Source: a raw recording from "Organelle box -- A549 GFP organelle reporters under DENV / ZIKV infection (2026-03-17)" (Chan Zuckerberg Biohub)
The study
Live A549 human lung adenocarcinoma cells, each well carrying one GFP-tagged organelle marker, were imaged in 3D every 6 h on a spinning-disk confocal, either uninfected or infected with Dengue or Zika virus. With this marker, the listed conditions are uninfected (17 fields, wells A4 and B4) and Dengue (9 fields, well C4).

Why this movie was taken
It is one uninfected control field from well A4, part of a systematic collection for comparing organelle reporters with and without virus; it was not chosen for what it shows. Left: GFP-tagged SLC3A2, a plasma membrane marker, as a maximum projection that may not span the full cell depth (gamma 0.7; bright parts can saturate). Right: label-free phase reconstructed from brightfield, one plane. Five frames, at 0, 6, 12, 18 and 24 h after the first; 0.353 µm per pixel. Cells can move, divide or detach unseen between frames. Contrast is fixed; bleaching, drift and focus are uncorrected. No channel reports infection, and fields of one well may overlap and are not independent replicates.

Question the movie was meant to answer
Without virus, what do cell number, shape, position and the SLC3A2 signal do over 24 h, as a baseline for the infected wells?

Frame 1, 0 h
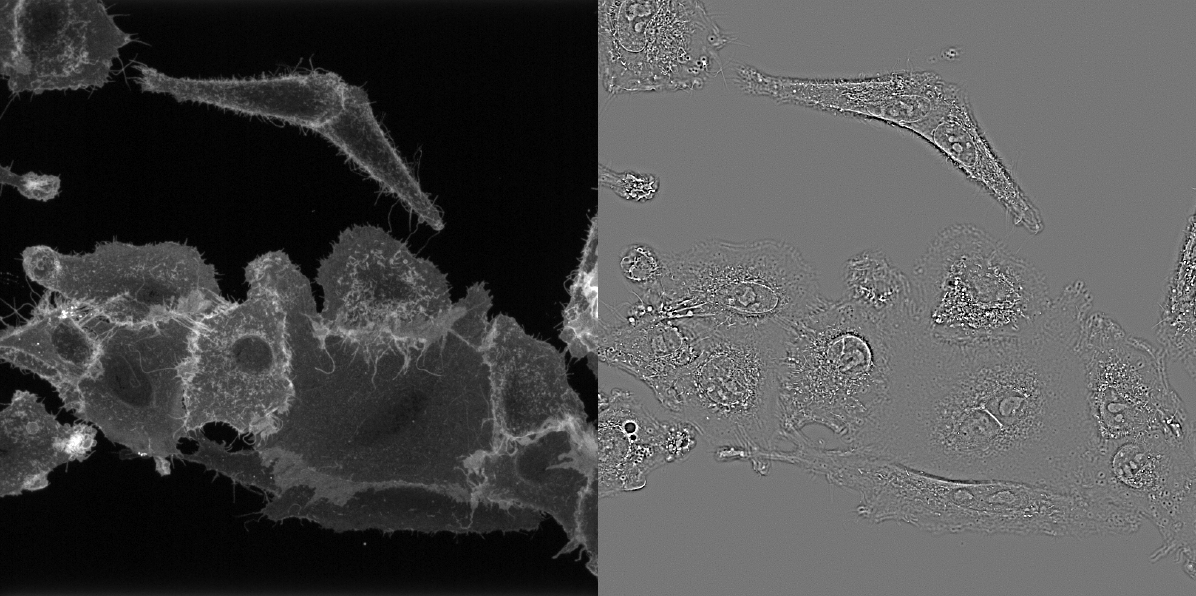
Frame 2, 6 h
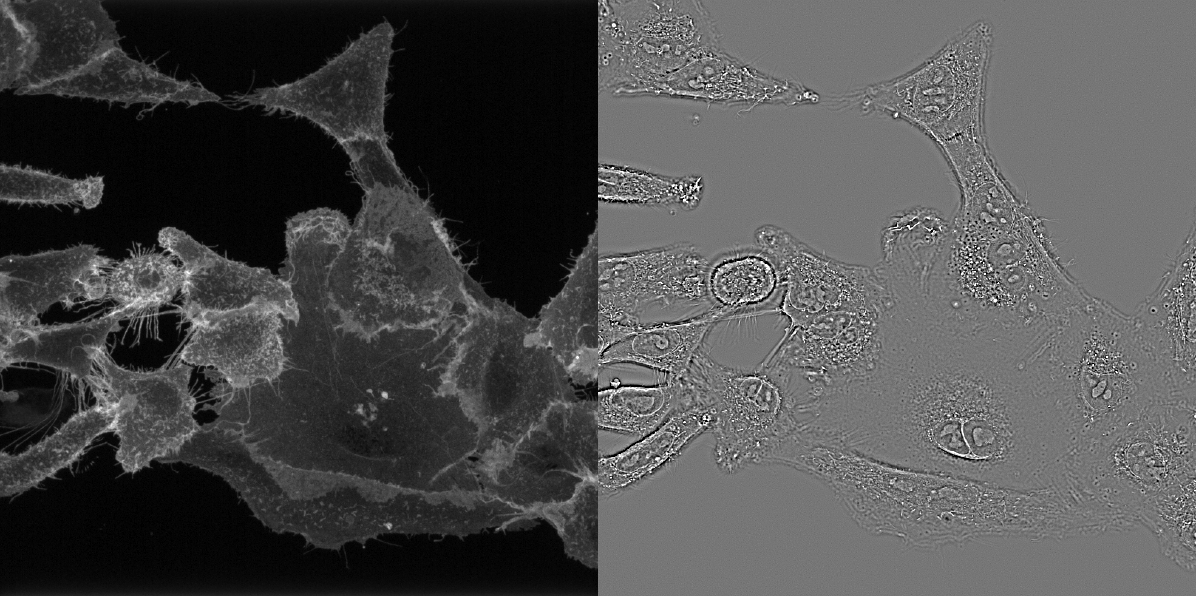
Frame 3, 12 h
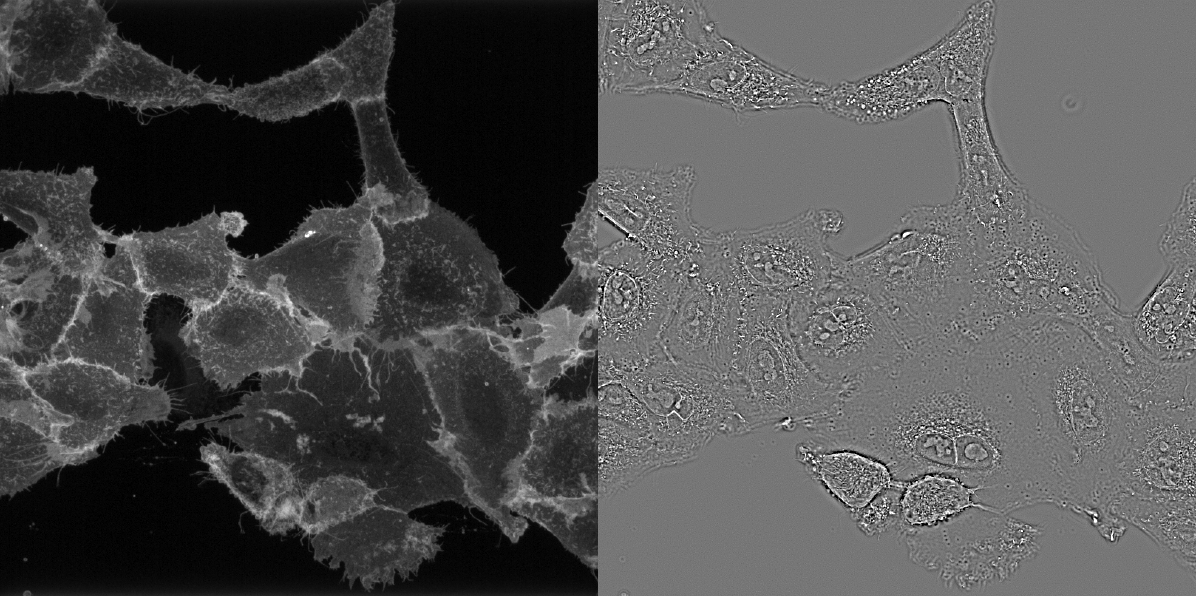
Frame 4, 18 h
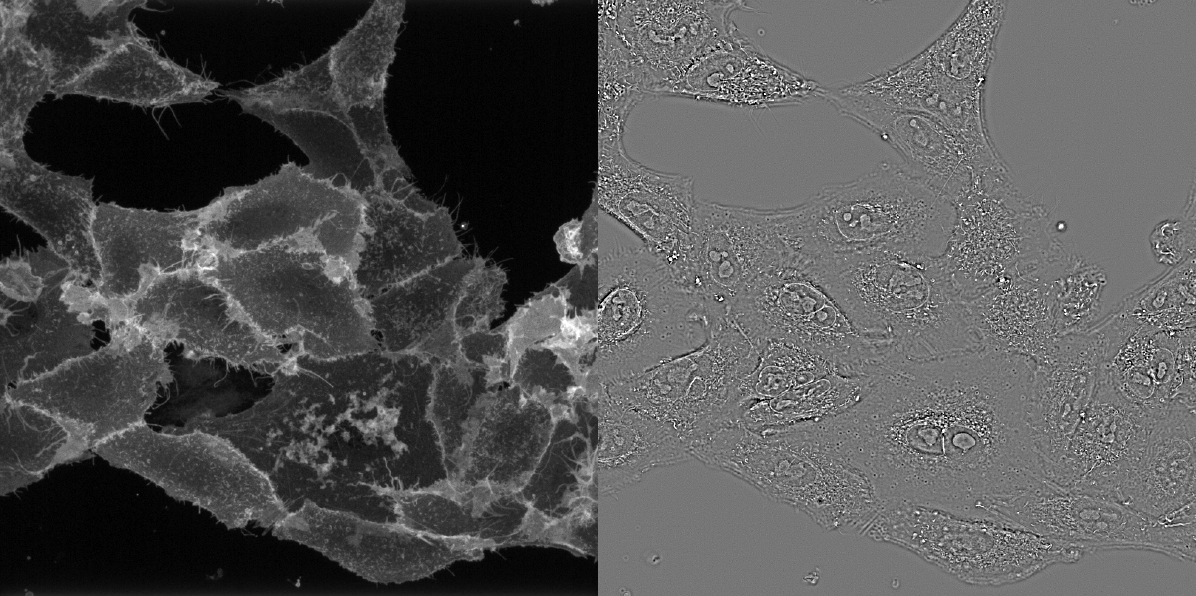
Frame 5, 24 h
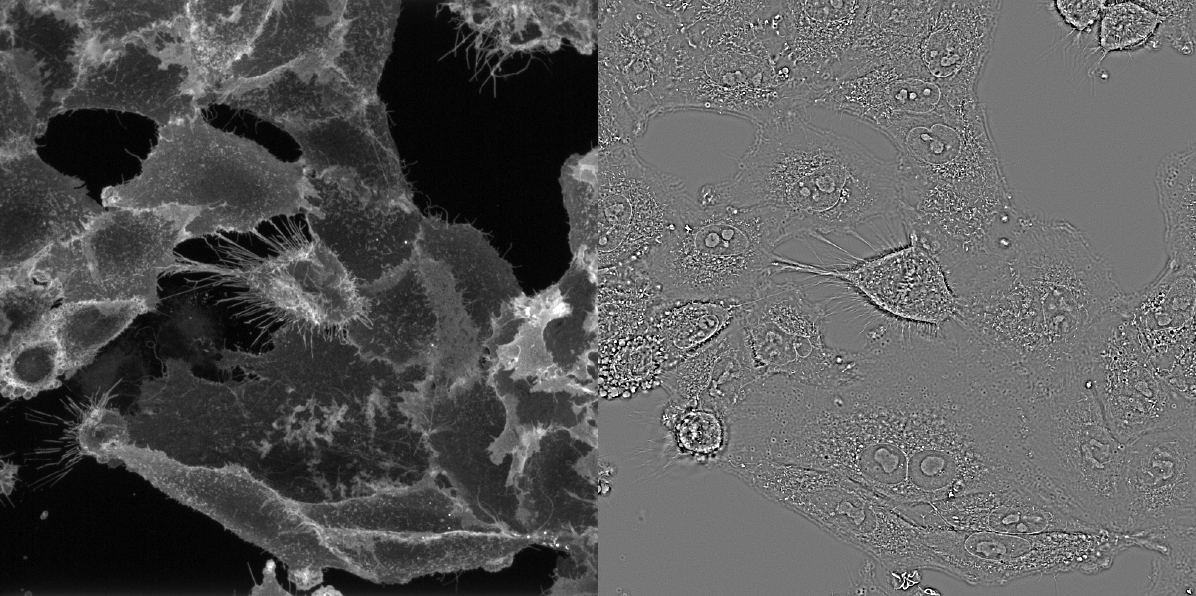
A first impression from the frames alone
One cell builds, branches and then disperses a lacy SLC3A2 network while the rest of its surface stays smooth. Seen: the cell has no such patches at 0 h. A few bright spots appear near the nuclei at 6 h, larger patches at 12 h, a branched, joined network at 18 h and scattered branched islands at 24 h. No other clearly visible cell shows the same sequence, and the surrounding surface stays dim and nearly free of ridges. Known: SLC3A2/CD98 moves through endosomes and lysosomes, and a plasma membrane can store area as folds. Inference: the branched outline looks more like a field of surface folds or a tubulated membrane compartment than separate round endosomes. Its central position could mean that membrane is being swept or delivered toward the middle of a very flat cell. An overlying fragment or neighbour's process is still possible. The 6 h interval does not show whether the islands at 24 h came from breakup or from new assembly.

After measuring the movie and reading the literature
Coarse membrane patches appear in one flat cell
Over a day, one very flat human lung cancer cell with two nuclei, uninfected, gained coarse bright patches of a surface-membrane protein around its nuclei while the rest of it stayed dim and smooth, but the images cannot show whether the patches lie on the cell, inside it or belong to another cell.

The tests that would settle what this is - optical sections, surface-only labelling, a second membrane marker and imaging every few minutes - could not be run. What follows describes 1 cell, in 1 of 6 movies viewed.

A broad, thin binucleate A549 cell in an uninfected field can be followed through all five frames by its paired nuclei. At 0 h its SLC3A2-GFP surface is nearly featureless. Compact spots lie near its nuclei at 6 h, larger patches at 12 h, a joined lacy field at 18 h and separate islands at 24 h. Area brighter than twice the cell's own median was 0, 38, 106, 426 and 309 µm2. Saturation and panel misregistration do not explain it. The increase in patch area to 18 h is seen; growth of one continuous structure is not, because pieces move between frames. The later 'dispersal' is weak: the largest piece halves, but total area in a wider box is 524 then 509 µm2.

The network is coarser than the perinuclear ridges of the cell above, about 2 µm against 1.1-1.4 µm, and has higher contrast, 3.0-4.0 against 2.0-2.4 times background. Part of that contrast comes from the host being dim: in absolute intensity the network is no brighter than the ridges.

Its depth is unresolved. At 24 h it leaves the nuclei clear (2.6% of nuclear pixels) and a strand lies between them, which suits membrane inside or moulded round the cell body. At 18 h it covers 39% of nuclear pixels, and its preference for granular cytoplasm at 18 h is gone at 24 h. A maximum projection collapses depth and may not span the cell, so it could merge separate layers into one 'network' or hide and reveal membrane as height changes; gamma was inverted before measuring. I favour this cell's own folds, invaginations or endosomes (about 55%, inferred) over another cell's membrane (about 30%), which some 24 h islands against neighbour edges support.

None of 5 other movies gave a clear repeat. One dim, broad cell at a field edge in the other uninfected well is a possible partial match, cropped and partly covered by a bright cell. The detectors were imperfect, so rarity is not established.

The record does not describe the structure and no paper was found. The nearest paper opened, PMC11006906, shows surface-continuous tubular membrane reservoirs in several human lines before infection; CD98 is known to enter endosomes and recycle (PMC3839925, PMC4594993). The ingredients are known. Nine searches, a limited look, did not find a day-long assembly of a coarse SLC3A2 lace in one flat cell.

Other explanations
1. Another cell's membrane (thin process, lamella or remnant) above or below, about 30%. For: overlap bands are the commonest coarse bright feature among detections, a few nearly isolated with fringed edges (other5 frame 3); 24 h islands lie against fringed neighbour edges; overlap with nuclei at 18 h; compact dots up to 8x background at 6 h, with another on a neighbouring cell, could be debris. Against: the main 18 h network joins no neighbour and shows no separate phase body; its mean 3.6x exceeds about 2x expected for two similar lamellae (0.078+0.059 gave 0.171; 0.084+0.071 gave 0.139), but a brighter neighbour could give it.
2. Ordinary perinuclear microridges, coarser in this cell or blurred by projection, about 10%. For: other cells (main upper cell; large cell in uninfected2_7) have perinuclear ridges with a dark nucleus, equally bright in absolute terms. Against: they are narrower.
3. Focus or limited projection depth revealing membrane already there, about 5%. For: the projection may not span the cell. Against: neighbours stay sharp by eye and build-up is seen over four frames in this cell; not excluded.

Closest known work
Nearest: PMC11006906 (passages opened): RAB10-positive tubular invaginations of plasma membrane, reservoirs continuous with the surface, in Henle 407 and several other lines before infection. Same: plasma-membrane markers in inward structures under basal growth. Differs: tubules; A549 and SLC3A2 not named in the passages read; no day-long build-up described there. Left as new, if the patches belong to this cell: a coarse SLC3A2-bright lace assembling over about 18 h in one flat A549 cell.
PMC3839925 (passages opened): internalised CD98 reaches EEA1 endosomes and, with lysosomal degradation blocked, LAMP1 compartments; cites CD98 entering recycling tubules directly. Same protein, internal pools; differs in HUVECs, antibody uptake, fixed cells.
PMC4594993 (passages opened): CD98 internalisation regulated by flotillin-1 and Arf6-mediated recycling in liver cancer cells. Differs: no lacy time course in the passages read.
PMC3751737 (not opened, abstract): plasma-membrane-connected compartments in infected and uninfected macrophages; different cell.
PMC4581547 (not opened, abstract): dorsal ruffles after HAS3 expression; induced.

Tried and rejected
First bright-patch detector gave no output. The second gave 1421 candidates, mostly borders and overlap bands, so its counts mean nothing; among the 40 largest the 18 h network was the only isolated lacy one by eye (contrast 3.94). The stricter detector recovered 6, 12 and 24 h patches but not the joined 18 h network, so it is not a sensitive negative. Saturation and panel misregistration were tested and rejected. Fixed-point sampling of the flat surface landed on neighbours and was not used. A total-GFP budget for the cell was not obtained.

